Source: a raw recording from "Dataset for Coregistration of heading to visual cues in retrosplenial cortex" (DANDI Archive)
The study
The authors ask how retrosplenial cortex aligns the sense of heading with visual landmarks. Awake, head-fixed mice stand in an air-floated circular chamber with visual cues on its wall. A motor turns the chamber and the mouse walks along with the floor, so its heading relative to the cues changed while its head stays still.

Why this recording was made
It is one of many, not chosen for what it shows. Here identical cues are on opposite walls; whether lights were on is not recorded. Male mouse SKKS092. Two-photon fluorescence (920 nm) of axons and boutons in retrosplenial cortex coming from the anterodorsal thalamic nucleus, virally labelled with GCaMP (6s in the file, 7b in the paper), brighter when an axon is active. One panel, 1.09 µm pixels, about 414 µm across. 180 frames, about 0.3 s apart, 0 to 53.7 s, an excerpt of a longer recording. Chamber still 0 to 3.8 s, then turning at about 20 degrees/s to the end; starting heading (56 degrees) regained at 22.4 and 40.6 s. Each frame averages 3 raw frames, binned 2x2 and smoothed, so brief events are blurred; contrast is fixed; motion and bleaching are uncorrected. The picture may be rotated or mirrored.

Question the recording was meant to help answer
Does the activity of these axons vary with heading relative to the cues, and if so, how?

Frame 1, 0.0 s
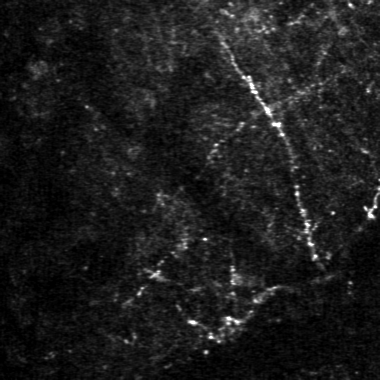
Axons from the anterodorsal thalamic nucleus run through retrosplenial cortex here, strung with boutons, the swellings where they release glutamate onto cortical cells. Other work shows that many anterodorsal neurons are head-direction cells, each firing most around one preferred heading; spikes let calcium into the axon and boutons, and GCaMP brightens, then fades over a second or so. Normally the vestibular system updates this compass and landmarks correct its drift. With the head fixed, vestibular turning signals are largely missing, so any heading tuning would have to lean on visual cues, if lit, and walking. The identical opposite cues also make headings half a turn apart look alike, so the test is whether an axon fires once or twice per revolution.

The chamber is still, at a heading of 56 degrees. One long beaded axon stands out along most of its visible length, crossing a much fainter fibre; a short stretch at the tissue edge and branched, bouton-bearing fibres elsewhere are also bright. The long axon may be firing near its preferred heading, but strong GCaMP expression or better focus would look the same, so only change over time can separate these. Dim fibres may be silent, weakly labelled or slightly out of plane.

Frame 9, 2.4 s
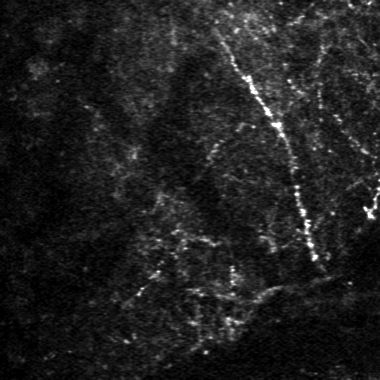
The long axon probably paused or slowed its firing and then resumed, although the chamber has not moved. It dims along its visible length by about a third, is faintest around 1.5 to 1.8 s, and recovers to at least its starting brightness by 2.4 s. That fits calcium clearing, then a new burst of spikes travelling through all its boutons. Its brightness is therefore not just strong labelling, but because the heading is constant, this fluctuation cannot itself be heading tuning. Irregular firing, or a shift in the internal compass, could produce it.

The edge stretch dips by about a fifth and recovers in step with it, so the two may be parts of one axon or share their drive. Other fibres change differently: the faint crossing fibre fades by 1.5 s and its far side stays dim, while beaded fibres nearby and in the lower network emerge. Separate axons may be firing independently, but a small focus shift could also swap fibres in and out, especially as part of the apparent crossing fibre returns without the rest.

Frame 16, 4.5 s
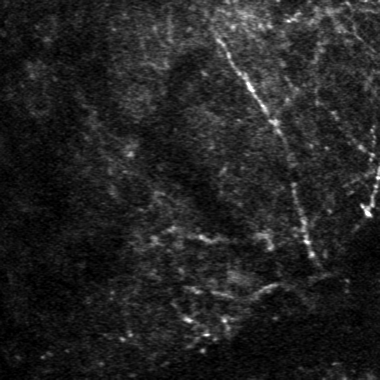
The long axon holds its high calcium for about a second and a half, so it probably kept firing while the heading was fixed, then dims just as the chamber begins to turn. It weakens slightly from about 3.6 s and by a further fifth between 4.2 and 4.5 s, after only about 12 degrees of rotation. Leaving its preferred heading could silence it, but head-direction tuning is usually broader than that, and GCaMP normally clears more gradually than that last step.

Brain movement probably adds to the step. By 4.5 s the tissue has shifted about 4 µm, the axon's separate boutons have blurred together, and other fibres have appeared toward the far upper edge, as if the mouse's first steps moved the focal plane. The tissue-edge stretch remains bright, so the loss is not uniform.

The crossing fibre and a lower beaded fibre fade before rotation starts, so turning did not cause those losses. Recovery at this heading a revolution later would favour tuning.

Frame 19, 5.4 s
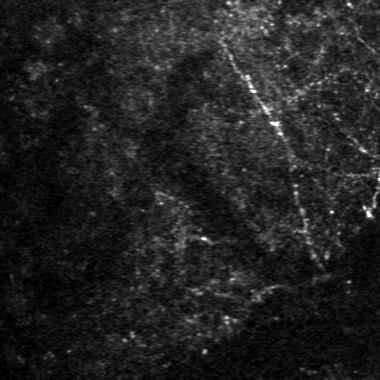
The long axon probably fires less as the chamber turns. By 5.4 s, about 32 degrees from the start, its separate boutons are sharp again, yet the shaft and especially its lower half are dimmer than at 4.5 s. If blur alone had caused the earlier dimming, refocusing should have restored the axon, so a real fall in calcium now looks more likely than I suggested. The decline over about a second also suits GCaMP clearing after spiking slows.

Other axons do not follow it. The beaded fibre crossing it reappears from 4.8 s and gains distinct boutons by 5.4 s, and a thin fibre meeting the edge stretch emerges alongside, while much of the lower network fades. Different cells could be taking over as the heading changes, as a head-direction population would. However, fine fibres appearing in one region while thicker ones vanish in another could equally mean that the tissue settled at a different depth, so tuning remains unproven.

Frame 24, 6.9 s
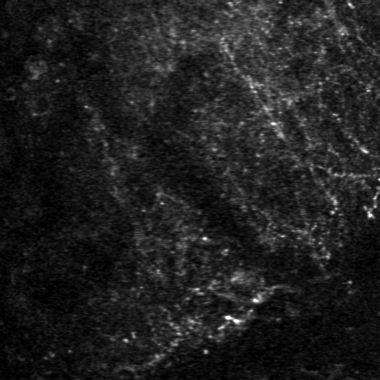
A different set of axons probably becomes active as the chamber reaches about 60 degrees from its starting heading. Along the lower tissue edge, a beaded fibre emerges by 6.3 s, then boutons farther along the edge brighten strongly through 6.6 and 6.9 s. Some were already faintly visible at 5.4 s and nearly lost at 6.0 s, so their rise fits calcium entering during new firing.

The long axon keeps losing calcium: its lower half is almost gone by 6.3 s and its upper half fades by 6.9 s. The arched crossing fibre also weakens, while a thin beaded fibre appears near the fibre meeting the edge stretch. Isolated bright boutons stay sharp and in place, making gross movement a poor explanation. Still, spikes should normally reach both halves of one axon, so its uneven loss may reflect a slight tilt of the focal plane or a dimmer half sinking into background. This exchange is what successive preferred headings would produce, but one pass cannot exclude timing by walking or chance.

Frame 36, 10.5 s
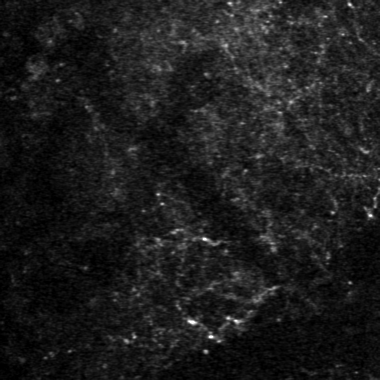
Activity probably passes to another set of axons as the chamber turns from about 60 to 130 degrees past its starting heading. At 7.2 to 7.5 s several fibres brighten together: beaded fibres that run beside and below the long axon, one that meets the fibre toward the edge stretch, and boutons along the lower edge. The long axon does not share this rise; its calcium keeps clearing through 7.5 s and is near baseline by 8.1 s, with neighbouring fibres now outlining part of its course. Most of the newly active fibres fade over the next one to two seconds, as expected when spiking stops and calcium clears. Such a shared rise could reflect similar tuning, a walking bout or a focus shift; the blur at 8.7 s shows that movement still intrudes.

The later change is more selective. Boutons farther along the lower edge light up by 9.9 s, and their joining shaft is clear at 10.5 s, while the neighbouring edge boutons dim but stay in place. A short fibre also emerges around a bouton that had stayed bright throughout. New firing explains this better than whole-field motion, but tuning needs a repeat at the same heading.

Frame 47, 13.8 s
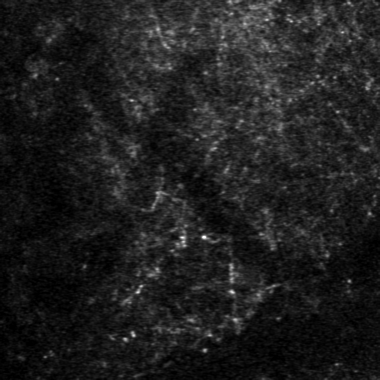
Another group of axons in the lower network probably starts firing as the chamber turns from about 130 to 195 degrees past its start. The lower-edge boutons active at 10.5 s lose calcium by 11.7 s. At 12.0 s, two beaded fibres appear abruptly, one running toward the lower edge and one slanting away, and both stay visible to 13.8 s. Fibres in the same two places were bright at 0 s, roughly half a turn away, which identical cues would allow. A kinked, branching fibre then brightens gradually from 12.6 s around a bouton already visible, which fits calcium filling an active axon.

The tissue looks hazy at 11.7 s, just before this sudden switch, so a focus shift may contribute. Still, the persistent bright bouton and several edge boutons hold their places, which argues against a large displacement. The edge stretch completes a slow fall that began about 3.5 s, alongside the long axon, so its brightness is activity as well as labelling.

Half a turn falls near 13 s, when identical cues would match the start. The long axon does not return, offering no support for twice-per-revolution firing in that axon, though focus limits this test.

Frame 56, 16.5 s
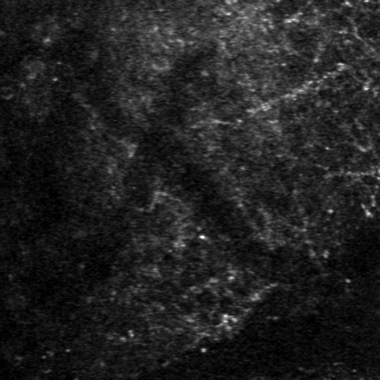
Activity probably passes through two more sets of axons as the chamber turns from about 195 to 250 degrees past its start. The two beaded fibres that appeared at 12.0 s fade from 14.4 s, while the boutons active near 10 s, farther along the lower edge, brighten again and regain a connecting shaft by 14.7 s. Fibres on both sides of a dark band, probably a vessel's shadow, light up with them, including one running from the persistent bouton; they could be parts of one axon or axons with similar timing. Most are dim by 15.6 s, fitting a short burst followed by calcium clearing. Lasting only about 20 degrees of turn, and firing at two headings about 85 degrees apart, these boutons do not look like a simple head-direction axon.

As they fade, the nearer lower-edge boutons rise modestly around 16 s. Far from this network, the crossing fibre strengthens from 14.4 s and stays bright at 16.5 s. The kinked fibre dims slowly. Blur and a small shift at 16.2 s leave some focus contribution likely.

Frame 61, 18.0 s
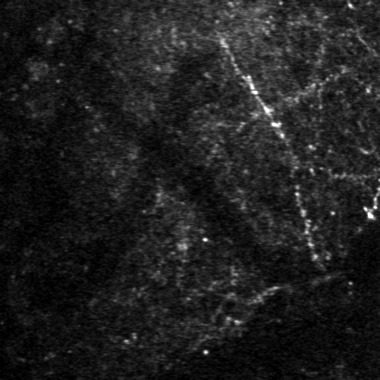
The long axon starts firing again about 110 degrees before the chamber returns to its starting heading. Between 16.5 and 16.8 s both halves light up together, and they stay bright through 18.0 s, as expected when a burst of spikes reaches all the boutons and firing then continues. The blur at 16.2 s could have hidden part of the onset, but the fibre crossing it and the persistent bright bouton stay visible before and after, so refocusing alone is unlikely.

The bright edge stretch recovers at the same moment. Both were also bright at the start, so they may share tuning, or even be parts of one axon. If the long axon stays active through 22.4 s, its firing range would span well over 100 degrees. That is broad, but plausible for a head-direction axon with slow GCaMP.

Meanwhile the crossing fibre stays at about the same brightness and the kinked fibre fades, so the rise is not general. Whether the long axon fires once per turn still needs another revolution.

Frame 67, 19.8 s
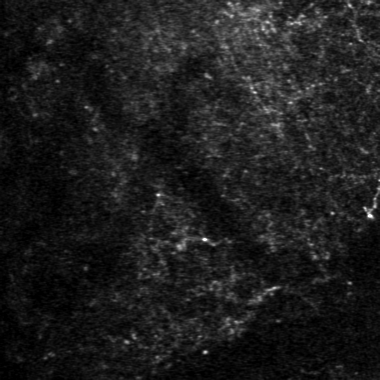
The long axon probably stops firing about 80 degrees before the starting heading returns. Both halves dim together from about 18.3 s and are nearly lost by 19.8 s, a gradual fall that suits calcium clearing after spikes stop. Its bright spell, from 16.8 s to about 18.3 s, covers only some 30 degrees, so the broad firing range I proposed at 18.0 s now looks unlikely unless it fires again before 22.4 s.

The edge stretch falls with it but more slowly, losing about a quarter by 19.8 s. That still allows it to be part of the same axon, since a thicker, brighter stretch can clear calcium more slowly, or to be another axon with similar firing.

Meanwhile other axons probably become active. Boutons toward the far upper edge brighten from 18.6 to 18.9 s, one lower bouton emerges, and by 19.8 s a fibre is clear around the persistent bouton. Upper-edge fibres also brightened at 4.5 s. That could reflect successive firing, but also a recurring tilt or depth change, although the persistent bouton and edge stretch stay sharp.

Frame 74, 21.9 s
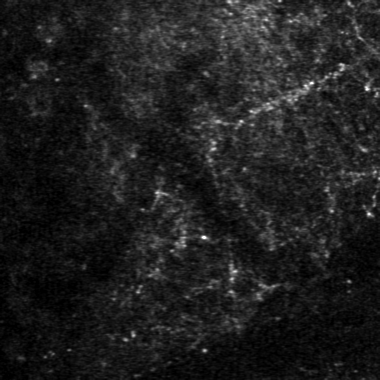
The fibre that crosses the long axon fires strongly just as the chamber nears its starting heading. Its boutons, faint at 19.8 s, become visible along more of its length by 21.0 s, then brighten sharply between 21.6 and 21.9 s, as expected when a fresh burst of spikes adds calcium. Boutons bordering the dark band brighten too and may belong to the same axon. The kinked fibre rises with it, about half a turn after it was last bright near 200 degrees. In the lower network, the row of boutons that lit up at 12.0 s lights up again by 21.0 s and stays visible. That is also about half a turn later, as identical opposite cues could produce.

The long axon does not join in; its last trace fades by 21.0 s. At 21.9 s the chamber is less than 10 degrees short of the starting heading, where this axon was bright before, so fixed tuning to the cues now looks doubtful for it. Its earlier burst, some 75 to 110 degrees ahead, could mean that the internal compass drifted, that its firing is unrelated to heading, or that focus hides it now. The edge stretch also dims, so a depth change may contribute.

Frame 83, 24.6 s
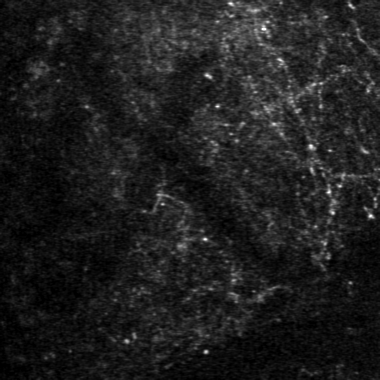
A second long axon, running alongside the first about 30 µm away, fires as the chamber passes its starting heading. Its lower boutons brighten by 22.2 s, and by 23.4 s, about 20 degrees past the start, they form a nearly continuous bright row along its whole length. By 24.6 s the row has lost almost half its calcium signal, the upper part first, as expected after a burst ends. Upper and lower parts rise together, so this is probably one axon filling with calcium rather than fibres drifting into focus.

The first long axon stays dark along its own course, and the edge stretch rises only slightly near 24.3 s. It was bright at this same heading before the chamber turned, so a whole revolution has now passed without fixed tuning showing in it. The second axon, by contrast, was dark at 0 s and at the matching point early in the first turn. A compass that drifts relative to the cues could hand this heading from one axon to the other, but one exchange cannot show that.

The crossing fibre weakens by 23.1 s, returns by 23.7 s, then fades. Its dip and return come with tissue shifts of 2 to 3 µm, so focus probably contributes there. The kinked fibre stays bright.

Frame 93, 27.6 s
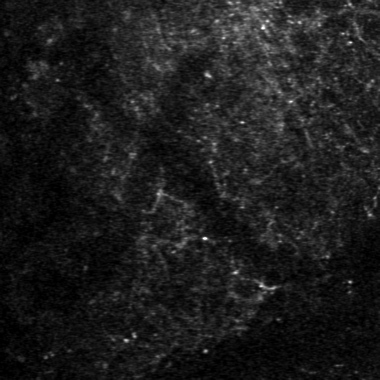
The second long axon stops firing as the chamber turns from about 45 to 75 degrees past its starting heading. Its boutons dim together from 24.6 s and are mostly lost by 26.1 s, a steady fall that suits calcium clearing. The crossing fibre dims too, and haze at 26.1 s leaves room for a small focus shift. The first long axon stays dark.

Other axons probably take over. A few boutons near the upper end of the dark band are bright from about 25 s. By 27.0 s, a beaded fibre lights up beside that band, and a short branched fibre at the lower edge brightens and stays strong to 27.6 s, while the persistent bouton remains sharp. This branch is not the set of lower-edge boutons that fired at 60 to 130 degrees on the first turn: those lie farther along the edge and stay dark now. Firing there has therefore not repeated at this heading, which weakens a simple heading account for them.

The kinked fibre is at its dimmest near 75 to 95 degrees and begins to recover at 27.6 s.

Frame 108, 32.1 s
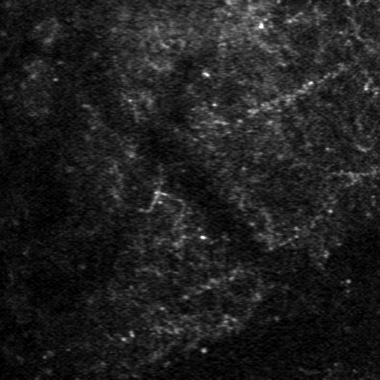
The crossing fibre and the kinked fibre are the axons most active as the chamber passes half a turn, about 105 to 195 degrees past its starting heading. The kinked fibre brightens from about 28 s and stays bright to 32.1 s. It was also bright near half a turn on the first revolution and near the starting heading at 22 to 24 s, so its calcium now rises about every half turn. That is what an axon driven by identical opposite cues would do. In rats, retrosplenial neurons can take on such twofold tuning in a twofold-symmetric environment [PMC9761682], but whether thalamic axons do so here is open.

The crossing fibre's long row of boutons appears from 30.0 s, weakens at 31.2 s and brightens strongly by 32.1 s. It too was bright near the starting heading at 21.9 s. However, its bright frames at 30.3 and 32.1 s coincide with tissue shifts of about 2 to 4 µm, as at 22.2 s, so refocusing probably exaggerates its rises.

The first long axon and the edge stretch stay dark. The branched lower-edge fibre loses calcium by about 30 s, and faint beaded fibres emerge in the lower network by 32.1 s.

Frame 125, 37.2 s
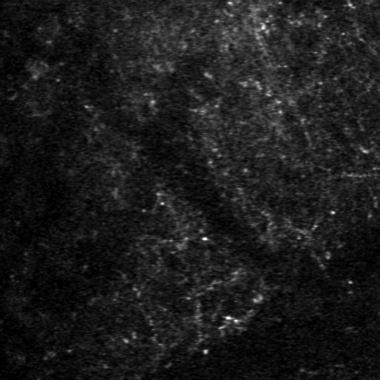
The lower-edge axons fire again, now about 210 degrees past the starting heading. Boutons along this edge brighten sharply by 33.0 s and their connecting shaft shows. They are the boutons that fired near 60 to 90 degrees on the first turn, about 140 degrees away; the pair that fired near 210 degrees on that turn is a different one, farther along, and shows only a weaker rise around 33.9 s. A curved fibre at the lower edge lights up with the main group at 33.0 s, supporting a shared burst.

The kinked fibre then loses calcium slowly and is mostly gone by 36.6 s, near 280 degrees. It was also dim from about 255 to 330 degrees on the first turn. Bright near the start and half a turn, dim between, it is the best candidate so far for twice-per-turn firing.

The first long axon stays silent, including between 250 and 280 degrees, where it fired on the first turn. That earlier burst was probably not fixed to heading, unless focus hides its repeat. The crossing fibre fades by 33.0 s.

The lower-edge boutons brighten again at 37.2 s, near 295 degrees, so irregular firing adds bursts that heading alone does not explain.

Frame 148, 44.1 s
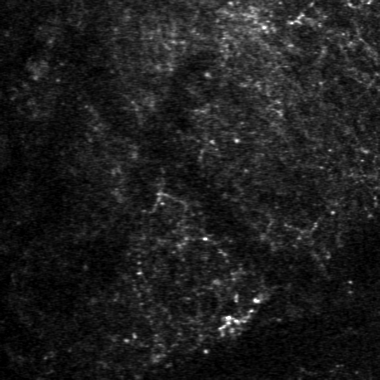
The first long axon fires near the starting heading, for the first time since the chamber was still. Absent at 38.4 s, its boutons appear abruptly by 39.3 s with the edge stretch, about 25 degrees before the start, and have lost more than half of their signal by 40.8 s. A whole revolution earlier it was silent here, so the match to the start is loose at best. Sudden, joint brightening of both halves still points to a real burst of spikes.

The lower-edge boutons clear calcium by about 41 s, then flare from 43.5 to 44.1 s, about 60 to 70 degrees past the start. A chain of boutons running down from the persistent bouton lights up with them. The same edge boutons fired at this heading on the first turn but not on the second, so they have repeated on two turns of three; their bursts at 33 and 37 s show they are not confined to this range.

The kinked fibre is clear from about 39.6 s and brightest near 42 s. It peaked close to the starting heading on the previous turn as well, so its pattern of brightening about every half turn holds. Small depth shifts, as at 40.5 s, remain possible.

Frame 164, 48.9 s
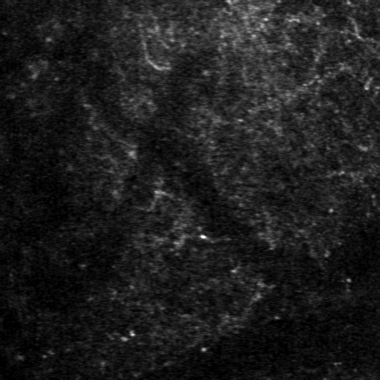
The lower-edge axons probably stop firing as the chamber turns from about 70 to 160 degrees past its starting heading. Their boutons dim steadily from 45.0 s and only faint traces remain by 48.0 s, a loss that suits calcium clearing. On the first turn these boutons also faded across this range; on the second they had not fired here at all.

The kinked fibre dims over the same interval, gradually from about 43 s to a minimum near 47 to 47.7 s, about 120 to 140 degrees, then recovers by 48.9 s as half a turn approaches. A slow fall and rise fits calcium better than the momentary haze at 46.5 s, and the persistent bouton stays sharp throughout. It dimmed between start and half turn on the second revolution too.

The crossing fibre then becomes active. Boutons beside the dark band appear at 47.4 s, the whole row reaching away from the band is clear by 48.0 s, and it has lost its band-side part by 48.9 s. The same row with its band-side boutons was bright at 21.9 s, near the starting heading. Its brevity fits a burst, but uneven fading could mean a focus shift. A smooth, hooked fibre brightens more gradually through 48.9 s.

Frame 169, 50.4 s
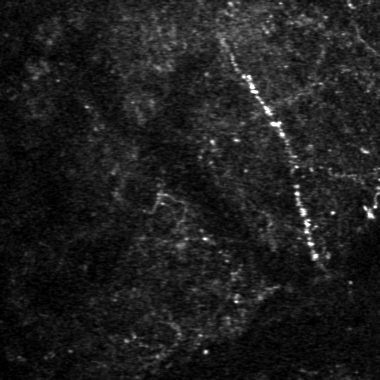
The first long axon fires strongly as the chamber passes half a turn. A few of its boutons show by 50.1 s, in both halves, and by 50.4 s, about 190 degrees past the start, a bright row fills it together with the edge stretch, as expected when a burst of spikes loads every bouton with calcium.

This burst comes about 11 s and just over half a turn after the one at 39.3 s, and half a turn from the heading where it was active at rest. Two opposite peaks are what identical cues could produce. But it stayed quiet at half a turn on both earlier revolutions and at the starting heading after the first, and it fired near 250 to 280 degrees on the first, so no fixed preference is shown.

The crossing fibre brightens from 49.2 s and dims as the long axon lights up. The hooked fibre fades, the persistent bouton weakens, and separate boutons sharpen after a shift and haze at 49.5 s, so refocusing may sharpen the jump. It cannot account for it: the kinked and crossing fibres do not jump. A curved fibre at the lower edge also emerges.

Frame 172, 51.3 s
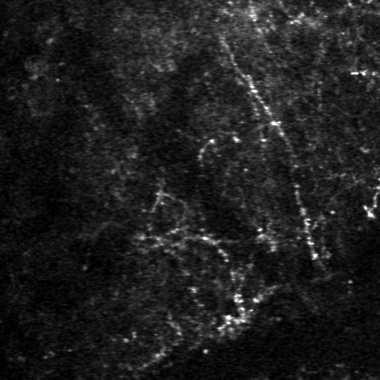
A group of lower-network axons probably begins firing together about 200 degrees past the starting heading, as the long axon stops. By 50.7 s, boutons light up from the persistent bouton down to the lower edge, and by 51.3 s the connecting shaft and a cluster across the dark band are clearer. The same lower-edge boutons and the same curved fibre flared near 210 degrees on the second turn, so this is a repeat at nearly the same heading and some of the best evidence here for heading-linked firing. The first turn's burst near 210 degrees is only a partial match: it involved the cluster across the band, but a different pair of edge boutons.

The long axon dims along its length over about a second, as calcium clearing would produce, and the edge stretch dims more slowly. Fibres at the far upper edge and a short bright row on the tissue's far side rise with the lower group at 50.7 s, while the long axon is still near its peak, so they are more likely joining that burst than replacing the long axon. The kinked fibre close to the lower group barely changes, making focus alone a weaker explanation.

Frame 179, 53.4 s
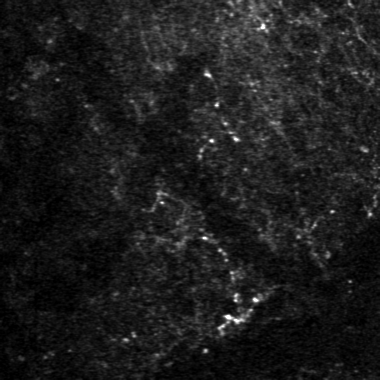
The lower-edge axons probably keep firing, or fire again, while their partners stop, as the chamber turns from about 210 to 250 degrees past its start. The cluster across the dark band and the curved lower-edge fibre fade by 52.8 s, but the lower-edge boutons are bright and sharp at 53.4 s. On the second turn the same boutons had dimmed by this heading, so their onset repeats better than their duration.

The long axon dims steadily in both halves until only traces remain, as calcium clearing would produce. Near 250 degrees, where it fired on the first turn, it again shows no burst, which leaves that one unrepeated on two later turns. The bright far-side row also fades.

A new row of boutons appears abruptly by 53.1 s, leading to an isolated bouton that was already bright. Boutons in the same place were briefly bright near 25.5 and 33 s. New firing could cause this, but haze at 52.2 to 52.8 s makes refocusing just as plausible. Three turns suggest heading-linked firing in some axons, without proving it.

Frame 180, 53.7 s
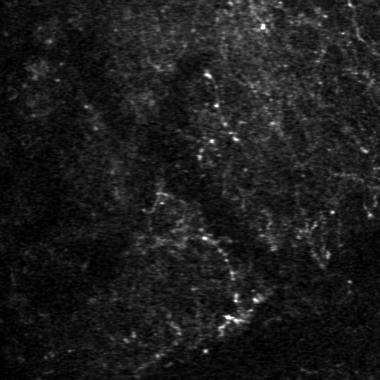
Little firing changes in the final 0.3 s, about 260 degrees past the start. The lower-edge axons still hold high calcium, with boutons bright and in place and only slightly weaker along the edge, while the chain running down from the persistent bouton remains distinct. Their activity therefore lasts to the end of the excerpt, but GCaMP clears too slowly to show whether they are still spiking. The long axon shows no new burst, so its first-turn firing near 250 degrees remains unrepeated.

The changes are mostly in thin fibres. One arm of the kinked fibre fades while its other arm stays visible, a thin fibre reappears along the lower edge, and a far-side fibre sharpens. Calcium should not clear this fast from only part of an axon, so a slight depth shift probably explains much of this exchange, although the reappearing fibres could also be starting to fire.

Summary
Anterodorsal thalamic axons carry spikes into retrosplenial cortex, where their boutons release glutamate. Spikes admit calcium, so GCaMP brightens and then fades over a second or two. In other work, many of these neurons signal head direction. Here the head stays still, so heading information would have to come mainly from visual cues, if lit, and from walking.

Before rotation, the long axon was bright, paused around 1.5 to 1.8 s and recovered by 2.4 s. Once turning began, sets of axons brightened and faded in succession. The long axon burst at 16.8 to 18.3 s, 39.3 s and 50.4 s, each time along its whole length and together with the bright stretch at the tissue edge, which is probably part of it or similarly driven. A second long axon alongside it fired once, at 22.2 to 24.6 s. The main lower-edge boutons were active around 6.6 to 9 s, 33, 37.5, 44.1 and 51 to 53.7 s, with a weaker rise near 16 s. A separate pair farther along fired near 10 and 14.7 s. The crossing fibre was bright near 16.5 to 17.7, 21.9 to 24, 30.3, 32.1 and 48 to 50 s, often when the tissue shifted by 2 to 4 µm. Joint, sudden changes in single axons probably reflect firing; many smaller changes could be focus.

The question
The movie answers it only in part. The long axon gives no fixed heading preference: measured from the starting heading, it was active at 0 degrees at rest, near 250 to 280 on the first turn, near 335 on the second and near 190 on the third, and silent on many other passes. A drifting compass or firing unrelated to heading would both fit. The main lower-edge boutons fired near 70 degrees on the first and third turns but not the second, and near 210 degrees strongly on the second and third, only weakly and later on the first. They also fired near 300 degrees once, and were bright at 0 s but dark at 21.9 s, at nearly the same heading. The kinked fibre is the best candidate: it was bright near 200 degrees, near the start, near half a turn, near the start and near half a turn again, and dim in between, about twice per turn as identical opposite cues could produce. Yet it was not bright at the start of the recording, and chance periodic drift could do nearly as well over so few cycles. Three turns, unrecorded lighting and focus shifts prevent a clear answer.

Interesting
First, the long axon dimmed and recovered before the chamber moved (1.5 to 2.4 s). Its firing may depend on arousal or an internal compass that wanders at fixed heading. I am fairly confident that firing changed, because the edge stretch changed with it while other fibres did not, but not why. Long stationary recordings with pupil, gait and a calcium-insensitive reference label would help.

Second, the kinked fibre peaked near 14.7, 23, 28 to 34, 42 and 52 s, roughly every half turn. It could be a thalamic axon with twofold tuning, as reported for rat retrosplenial neurons in symmetric surroundings [PMC9761682], or depth could change with the chamber. Isolated bright boutons and the sideways movement of the tissue showed almost no half-turn rhythm, which favours firing. My confidence is low to moderate. More turns in both directions, with one cue removed and in darkness, would test it.

Third, a single bouton near the dark band stayed bright through most of the movie while fibres joined to it came and went. It could hold high resting calcium, express more GCaMP, or be autofluorescent. I am fairly sure it persists, but not of its cause. Imaging at a calcium-insensitive wavelength and silencing the thalamic neurons would distinguish these.

